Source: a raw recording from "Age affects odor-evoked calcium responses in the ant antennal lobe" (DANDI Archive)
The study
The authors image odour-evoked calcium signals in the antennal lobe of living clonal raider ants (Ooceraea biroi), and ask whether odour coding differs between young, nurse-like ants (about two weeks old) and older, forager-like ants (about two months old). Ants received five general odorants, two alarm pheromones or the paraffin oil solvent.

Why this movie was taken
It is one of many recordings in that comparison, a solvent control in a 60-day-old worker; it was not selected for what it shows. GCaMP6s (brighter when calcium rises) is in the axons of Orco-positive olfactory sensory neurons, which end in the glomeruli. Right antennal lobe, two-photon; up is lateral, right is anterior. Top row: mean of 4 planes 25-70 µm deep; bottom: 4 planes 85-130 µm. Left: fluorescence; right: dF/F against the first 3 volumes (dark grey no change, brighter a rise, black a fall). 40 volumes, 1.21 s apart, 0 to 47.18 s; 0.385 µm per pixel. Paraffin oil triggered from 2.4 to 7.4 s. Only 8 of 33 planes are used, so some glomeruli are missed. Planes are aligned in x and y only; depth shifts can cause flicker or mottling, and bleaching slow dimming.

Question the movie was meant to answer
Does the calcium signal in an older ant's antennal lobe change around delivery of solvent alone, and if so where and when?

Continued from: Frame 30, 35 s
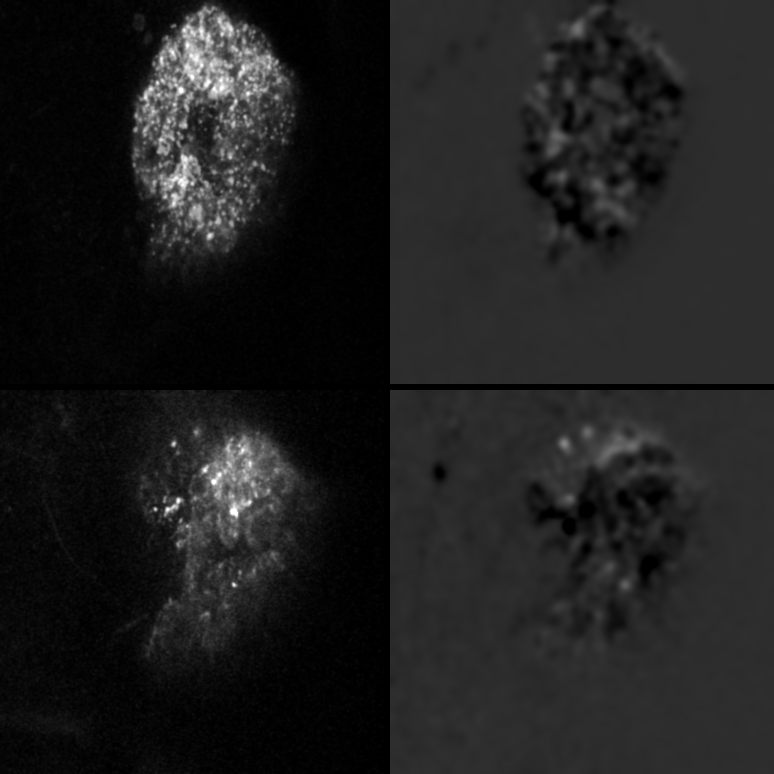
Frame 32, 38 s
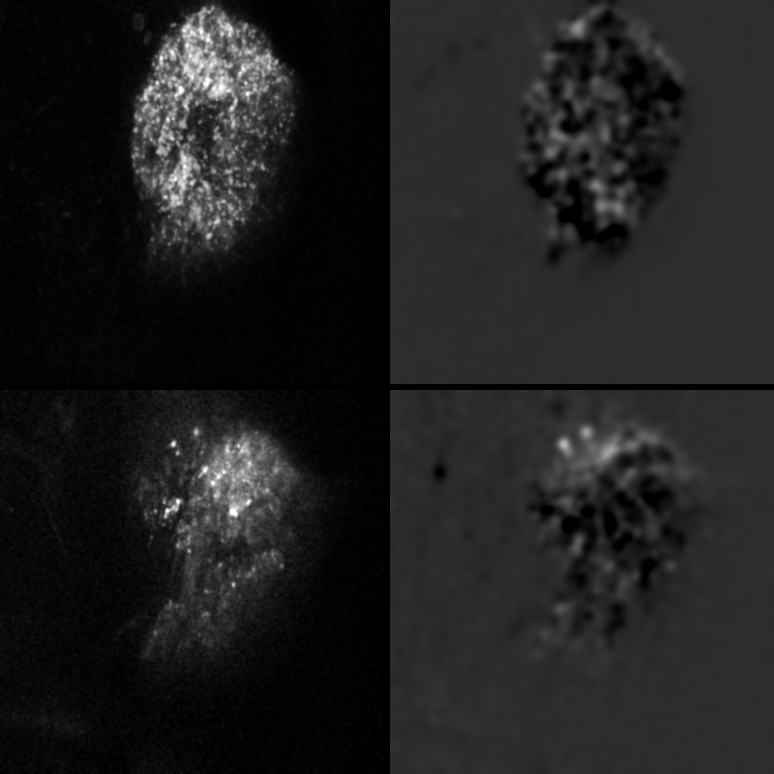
The brain probably settles a little further at 36 s and is then displaced again by 38 s, with no new glomerular activity about 30 s after delivery ended. At 36 s the shallow mottling and medial dark band soften, whereas the deep posterolateral puncta and lateral rim hold their modest rise, so the deep tissue does not follow this last bit of settling.

By 38 s the medial band is broad and dark again and the patch beside it brightens. Deeper, the puncta strengthen, the neuropil between them and the rim rises, and the gap sharpens. This is the pattern of 33 s once more, with gain and loss side by side, which favours movement over glomerular firing.

The streak bordering the gap also regains brightness toward its anterior end, and the dark spot there shrinks. Its return with the displacement makes tissue leaving the planes the likelier reason for its fading at 35 s than reduced calcium. The strand punctum stays dark.

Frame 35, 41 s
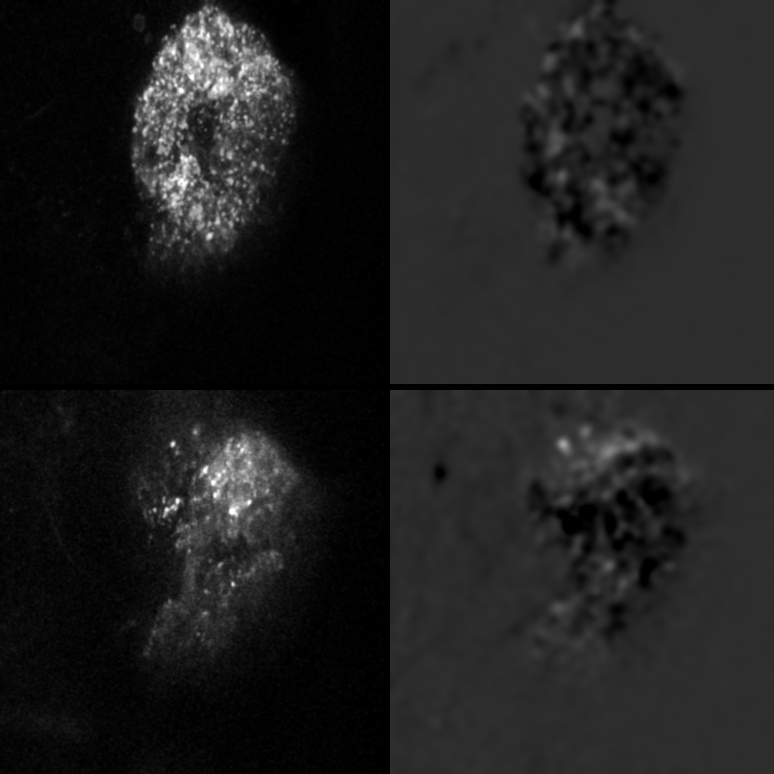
The brain probably holds its displaced position through 39 s, then moves partly back, with the two depths out of step and no new glomerular activity nearly 34 s after delivery ended. At 40 s the deep posterolateral puncta, lateral rim and medial patch weaken clearly, while the shallow dark band holds and the patch beside it fades only in part. At 41 s the shallow band thins, the patch fades further and the dim core becomes better defined, whereas the deep rises partly recover and the central deep neuropil darkens again.

Because planes within a volume are imaged at slightly different times, a movement during the scan could reach one depth's image first; tilt could also separate them. The deep dip and recovery alone could suggest fluctuating calcium in the puncta, but the darkening alongside their recovery fits displacement better. The shallow release resembles those at 30 and 35 s, again without a sustained glomerular rise. The strand punctum stays dark.

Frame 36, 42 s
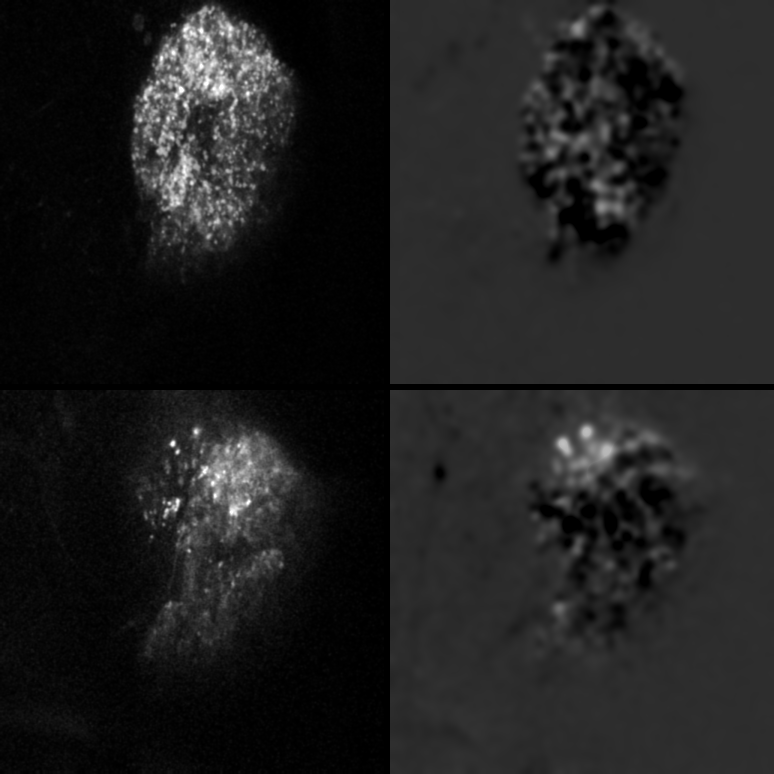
The brain is probably displaced again within about a second of its partial return, with no new glomerular activity separable from it about 35 s after delivery ended. In the shallow neuropil, the medial margin darkens back into a broad band, the patch beside it brightens, and mottling sharpens across the oval.

Deeper, the posterolateral puncta strengthen and more labelled specks and streaks become distinct between them and the main neuropil. The streak bordering the gap also becomes more continuous, and the deep medial patch brightens again to about its level at 27 s. Newly resolved structures, alongside renewed shallow losses, fit movement through the planes better than calcium entering terminals already in view.

The match with earlier displacements is not exact: the lateral rim becomes patchier, brighter at its posterior end and weaker farther anterior, as the puncta brighten. A slightly different depth or tilt is the likely reason; separate calcium fluctuations in the puncta cannot be excluded, but would have to outlast the next release. The strand punctum stays dark.

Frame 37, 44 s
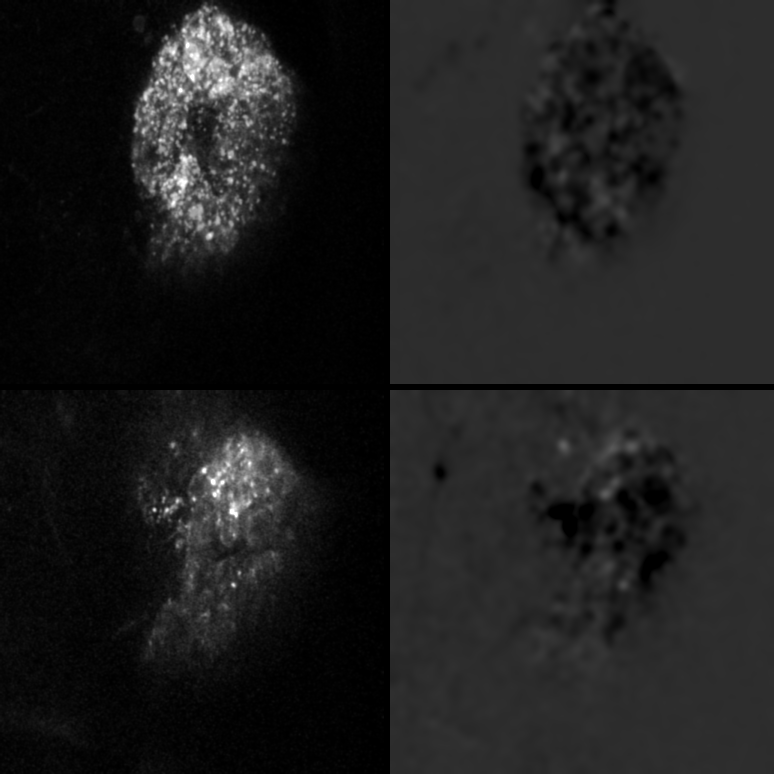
The brain probably moves back toward its starting depth at both levels together, with no new glomerular activity about 36 s after delivery ended. In the shallow neuropil, the medial dark band breaks into smaller spots as the raised patch beside it fades, the mottling softens and the dim core becomes clearer. Losses refilling as gains subside fits a mechanical return better than calcium clearance.

Deeper, most of the posterolateral puncta and specks disappear, leaving one faint rise. They did not outlast this release, which weakens the case for separate calcium fluctuations there. The streak bordering the gap is replaced by a thin dark cleft, and the anterior edge darkens as it did at 35 s, so that tissue has probably left the planes again.

The return is incomplete: the lateral rim stays weakly raised, and the central and posterior deep neuropil stays below baseline. The strand punctum is still dark, unaffected by this large release.

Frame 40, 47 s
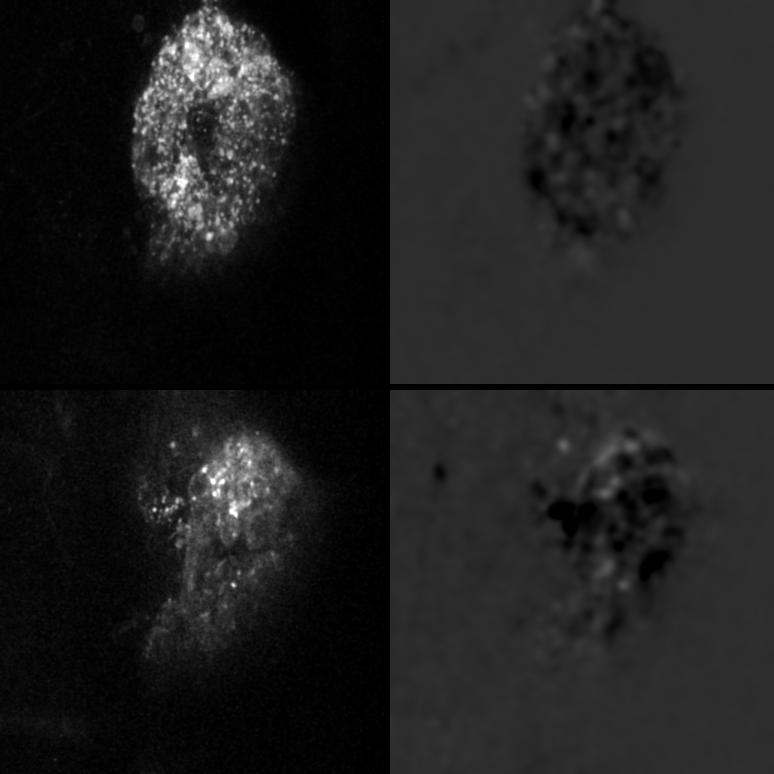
The brain probably settles close to the partly returned position it reached at 44 s, and the sensory axons end the recording without new glomerular activity nearly 40 s after delivery ended. In the shallow neuropil the medial dark margin persists through 46 s, then softens with the surrounding mottling by 47 s, leaving the oval about 9% dimmer than at the start. Residual displacement, perhaps with bleaching, explains that better than a coordinated fall in calcium.

Deeper, the lateral rim and one posterolateral punctum stay modestly raised while the posterior cluster, the paired puncta beside it and the anterior edge remain dark. This lasting mix suggests the lobe has not regained its starting depth or tilt, although slow calcium changes in individual terminals cannot be excluded. The strand punctum's loss shrinks slightly, so it was not permanently gone.

Across this trial, no strong glomerular input followed solvent or airflow. The one candidate is the punctum at the posterior margin of the deep neuropil, which rose by up to about 28% around the start of delivery, outside the displacement at 7 s, and stayed raised until about 28 s. Its later loss shows that drift affects this spot, so a weak response is possible but unproven. Responses hidden by movement, or lying in unsampled planes, remain possible.

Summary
Odorant receptors and Orco convert odour binding into spikes in the antennal sensory neurons. Calcium entering their axon terminals in the antennal lobe then triggers transmitter release onto projection neurons and local interneurons. GCaMP6s reports only that sensory input. In this older ant no strong glomerular rise accompanied paraffin oil (2.4-7.4 s) or followed in the next 40 s. A weak candidate did: a punctum at the posterior margin of the deep neuropil rose to about 27% by 4-5 s, stayed 10-24% above baseline for most of the time from 8 to 28 s, then faded and ended below baseline.

The larger changes were probably movement. The lobe shifted about 3 µm laterally at 4 and 7 s, and both depths changed abruptly at 7 s before partly settling at 8 s. Displacement recurred at 11 s, mainly shallow, and at 16-18 s, built up and held from 23 to 29 s, and returned around 33-34, 38-40 and 42 s with partial releases between. In the larger displacements the shallow medial margin darkened beside a raised patch as deep posterolateral puncta appeared. The close match between 27 and 38 s supports repeated movement. By 47 s the shallow lobe was near its starting appearance, about 9% dimmer, while the deep posterior cluster and anterior edge remained dark.

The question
The movie answers this partly. One compact change is timed to solvent delivery: the posterior punctum, at 2-5 s, with a weaker rise in its neighbour that was over by 11 s. The rise is present at 5 s, when the lobe is near its starting position, which favours calcium; but it is small, the baseline there already varied by 10-15%, and the spot later drifts below baseline. The strongest changes come late, at 23-29, 33-34, 38-40 and 42 s, along the shallow medial margin and in the deep posterolateral puncta and lateral rim. They combine gains with losses and largely reverse by 47 s, so displacement is more likely than solvent-evoked input. Other recordings show what a clear response looks like: in this same ant ethylpyrazine raised one deep anterior spot by about 75% by 8 s. Weak responses masked by movement or in unsampled planes cannot be excluded.

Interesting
1. Paraffin oil may not be silent. In another 60-day-old worker given paraffin oil alone, puncta at a similar posterior site rose by more than 80% at 4 s and stayed up for most of the recording; a third ant showed no comparable onset. Vapour, humidity, airflow or residual odour could drive it; in honey bees, air pulses alone activate glomeruli (PMC8691435). Confidence that the weaker rise here is the same response is low. Repeated blank-air and solvent trials with a calcium-insensitive marker would test it.

2. The brain seems to switch between preferred positions, with holds of about one to six seconds. Muscle contractions or haemolymph pumping could drive this; the shift near delivery's end might be a reaction to airflow or chance. I am fairly confident of movement, but not of its cause. Filming the antennae and mouthparts would help.

3. The shallow neuropil surrounds a dim core that persists throughout. It could hold projection-neuron and interneuron processes, or tracts, rather than Orco-positive terminals. The core is clear, its identity a guess; synapsin staining with dye-filled projection neurons would test it.

4. The strand punctum far posterior to the deep lobe darkens from 12-15 s, falls to about a quarter of its starting brightness by 33 s regardless of the releases, and recovers slightly at 45-47 s. It could be a labelled axon with falling calcium, or tissue that drifted out of the planes; confidence is low. Tracing it through all 33 planes with a structural marker would separate these.

